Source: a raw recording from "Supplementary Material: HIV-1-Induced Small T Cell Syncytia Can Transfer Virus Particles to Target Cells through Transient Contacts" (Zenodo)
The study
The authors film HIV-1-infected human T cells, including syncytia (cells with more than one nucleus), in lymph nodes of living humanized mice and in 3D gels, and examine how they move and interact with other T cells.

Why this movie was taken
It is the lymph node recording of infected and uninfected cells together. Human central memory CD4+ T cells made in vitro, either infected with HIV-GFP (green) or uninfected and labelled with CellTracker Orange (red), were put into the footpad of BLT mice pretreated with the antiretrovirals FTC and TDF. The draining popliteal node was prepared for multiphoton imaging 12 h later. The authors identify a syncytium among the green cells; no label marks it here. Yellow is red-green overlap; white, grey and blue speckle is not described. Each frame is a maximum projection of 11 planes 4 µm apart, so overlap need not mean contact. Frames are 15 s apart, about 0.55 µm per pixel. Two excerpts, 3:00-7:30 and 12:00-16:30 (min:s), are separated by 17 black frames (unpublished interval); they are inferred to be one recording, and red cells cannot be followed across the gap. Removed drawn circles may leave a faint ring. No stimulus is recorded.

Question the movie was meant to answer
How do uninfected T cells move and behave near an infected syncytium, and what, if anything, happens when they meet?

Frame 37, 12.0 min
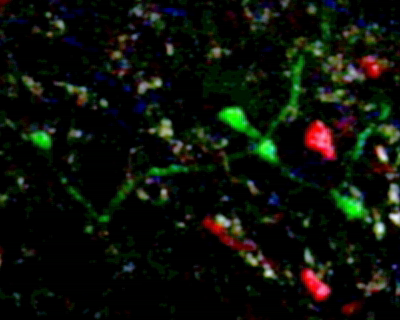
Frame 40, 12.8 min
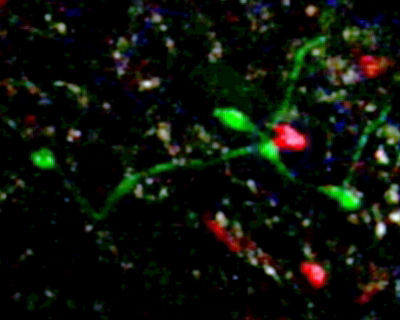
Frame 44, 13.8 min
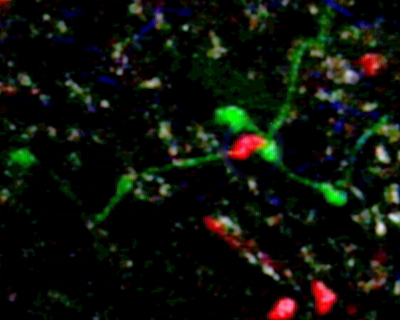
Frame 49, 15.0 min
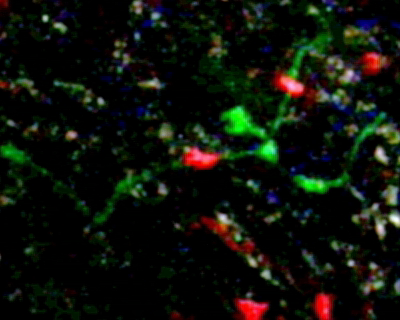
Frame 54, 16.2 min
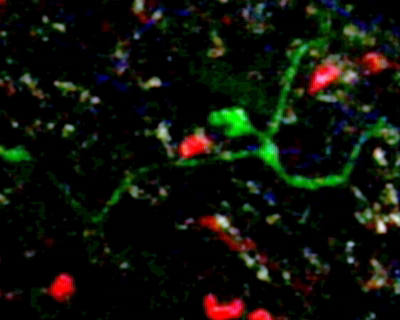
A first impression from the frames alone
An infected 'neighbour' slides along a strand to the body and flattens into one continuous curved band. Seen: at 12.0 min the neighbour is a compact GFP-bearing bulk with a strand on the body side and another arm behind it. The bulk moves toward the body while the second arm stays in line. By about 14.5 min it hangs as a side bulge on one line, and by 16.0-16.5 min the GFP is spread along a smooth U-shaped band from the body through the arm. Inference: a separate crawling T cell should bring its rear with it. A bulge moving along a fixed line and then spreading out fits a lobe or cytoplasm travelling inside one branched syncytium, or a very recent fusion of two infected cells. The background does not describe this. Two overlapping GFP cells could look the same in projection.

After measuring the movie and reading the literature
Infected cell lobe slides along strand and flattens
In a mouse lymph node, one rounded lump of an HIV-infected T cell moves past a fork in a thin green network and then stretches into a thin curved band; it may be part of a branched or tethered infected cell, but this movie cannot show whether it is one cell or two.

The test that would decide the question cannot be run here. Only maximum projections over 40 um exist, without a nuclear label or photobleaching, so whether the sliding lump and the presumed syncytium are one cell remains untested. What follows concerns one event in one movie.

The movement itself is real. Between 12.0 and 14.75 min the green bulk travels 21.5 um at 7.8 um/min, then stalls. Its length goes from about 20 to 47 um and its thickness from about 11 to 6 um. Thinning holds at four thresholds; lengthening is clear at three and fails at the highest, where the band breaks up. Drift is at most half a pixel in this excerpt. GFP is only roughly conserved: the loss is 15-26% at three thresholds and 59% at the strictest, and early saturation hides some of it.

The reader argued that a separate crawling cell should bring its rear along. The arm is not shown to be a rear. It stands at nearly the same place in both excerpts, and by eye its foot meets the front or middle of the bulk at 12 min, before the bulk passes it. Long tethers on infected T cells are also described, so a rear left behind would not exclude a separate cell.

Continuity gives a mixed answer. Body and bulk are joined above every speckle value in 5 of 5 frames from 15.5 to 16.5 min, but in only 9 of 19 frames of the whole excerpt by that strict measure, 15 of 19 by a lenient one. In the first excerpt, the link is above chance in 9 of 19 frames and faint. Body brightness shows no step, though saturation limits that test. Projection alone could create the join, and depth changes could alter the apparent shape; neither easily makes the 21 um movement.

I put a lobe of an existing branched syncytium, or an already tethered infected cell, at about 0.5 together; a separate cell stretching along a track at 0.38; fusion in view at 0.07; projection or another artefact as the main cause at 0.05. Blue signal along the arm is weak evidence for a fibre, since another green arm shows nearly as much.

The source paper uses this movie for contacts with uninfected cells. It already describes elongated syncytia that change length, and its Methods measure 'multi-branched syncytia'. What remains new is this one lobe passing a fork and thinning into a band. The primary tether paper could not be opened. The result is a well-resolved example of a known kind, with identity and mechanism unproven.

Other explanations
(1) Separate infected T cell crawling along a tissue fibre or shared track and elongating: about 0.38. For: T-cell-like speed, near-background gaps in frames 37, 42 and 49, no body GFP change. The arm's blue (45-54) exceeds the two background boxes (11-38), but the upper arm of the body reads 34-46 as well, so blue is only weak support for a fibre. Against: late link above null in 5 of 5 frames. A rear left in place does not exclude it, since long tethers are described. 
(2) Fusion of two infected cells in frames 37-55: about 0.07. For: link stronger late (48-76 in frames 51-55, up to 38 in 37-45). Against: link at times above null from frame 38 and in 9 of 19 excerpt-1 frames; no body brightness step, though saturation limits that test. 
(3) Artefact or projection as the main cause: about 0.05. Drift is too small, and the change is progressive over 19 frames. But overlap at different depths can produce the apparent join, and tilt or depth change can alter apparent length and thickness.

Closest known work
Nearest opened: PMC4690882 (the source paper). Same: branched, elongated infected entities in lymph node, changing length, lobes merging. Left as new: one lobe passing a fork and thinning into a band, not found in the passages read. 
PMC5289631 (opened; review): summarises Env-dependent elongated infected T cells with long membrane tethers in humanized mice; same morphology, no such lobe movement in the passages read. 
PMC3470742 (Murooka et al., the primary tether paper): not in the open collection, unread. 
PMC5709493, PMC10355284 (nanotubes in HIV infection): search abstracts only, not opened.

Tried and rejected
Fixed-path kymograph: shows the bulk advancing and two maxima in frames 52-54, but misses it before frame 39. Threshold-90 segmentation jumped between objects; replaced by four thresholds. Threshold 100 did not support the length claim and gave a 59% GFP loss. Bulk-arm continuity is 2-50 and often within the null; no claim of full continuity through the arm. Speckle null is lenient: most random pairs give 2, and it uses another region and straight corridors. Excerpt-1 continuity, added now, is weak (9 of 19). Other green bulbs (5 regions tried) segmented too unstably to count repeats. Body brightness as a fusion test: no step, limited by saturation.

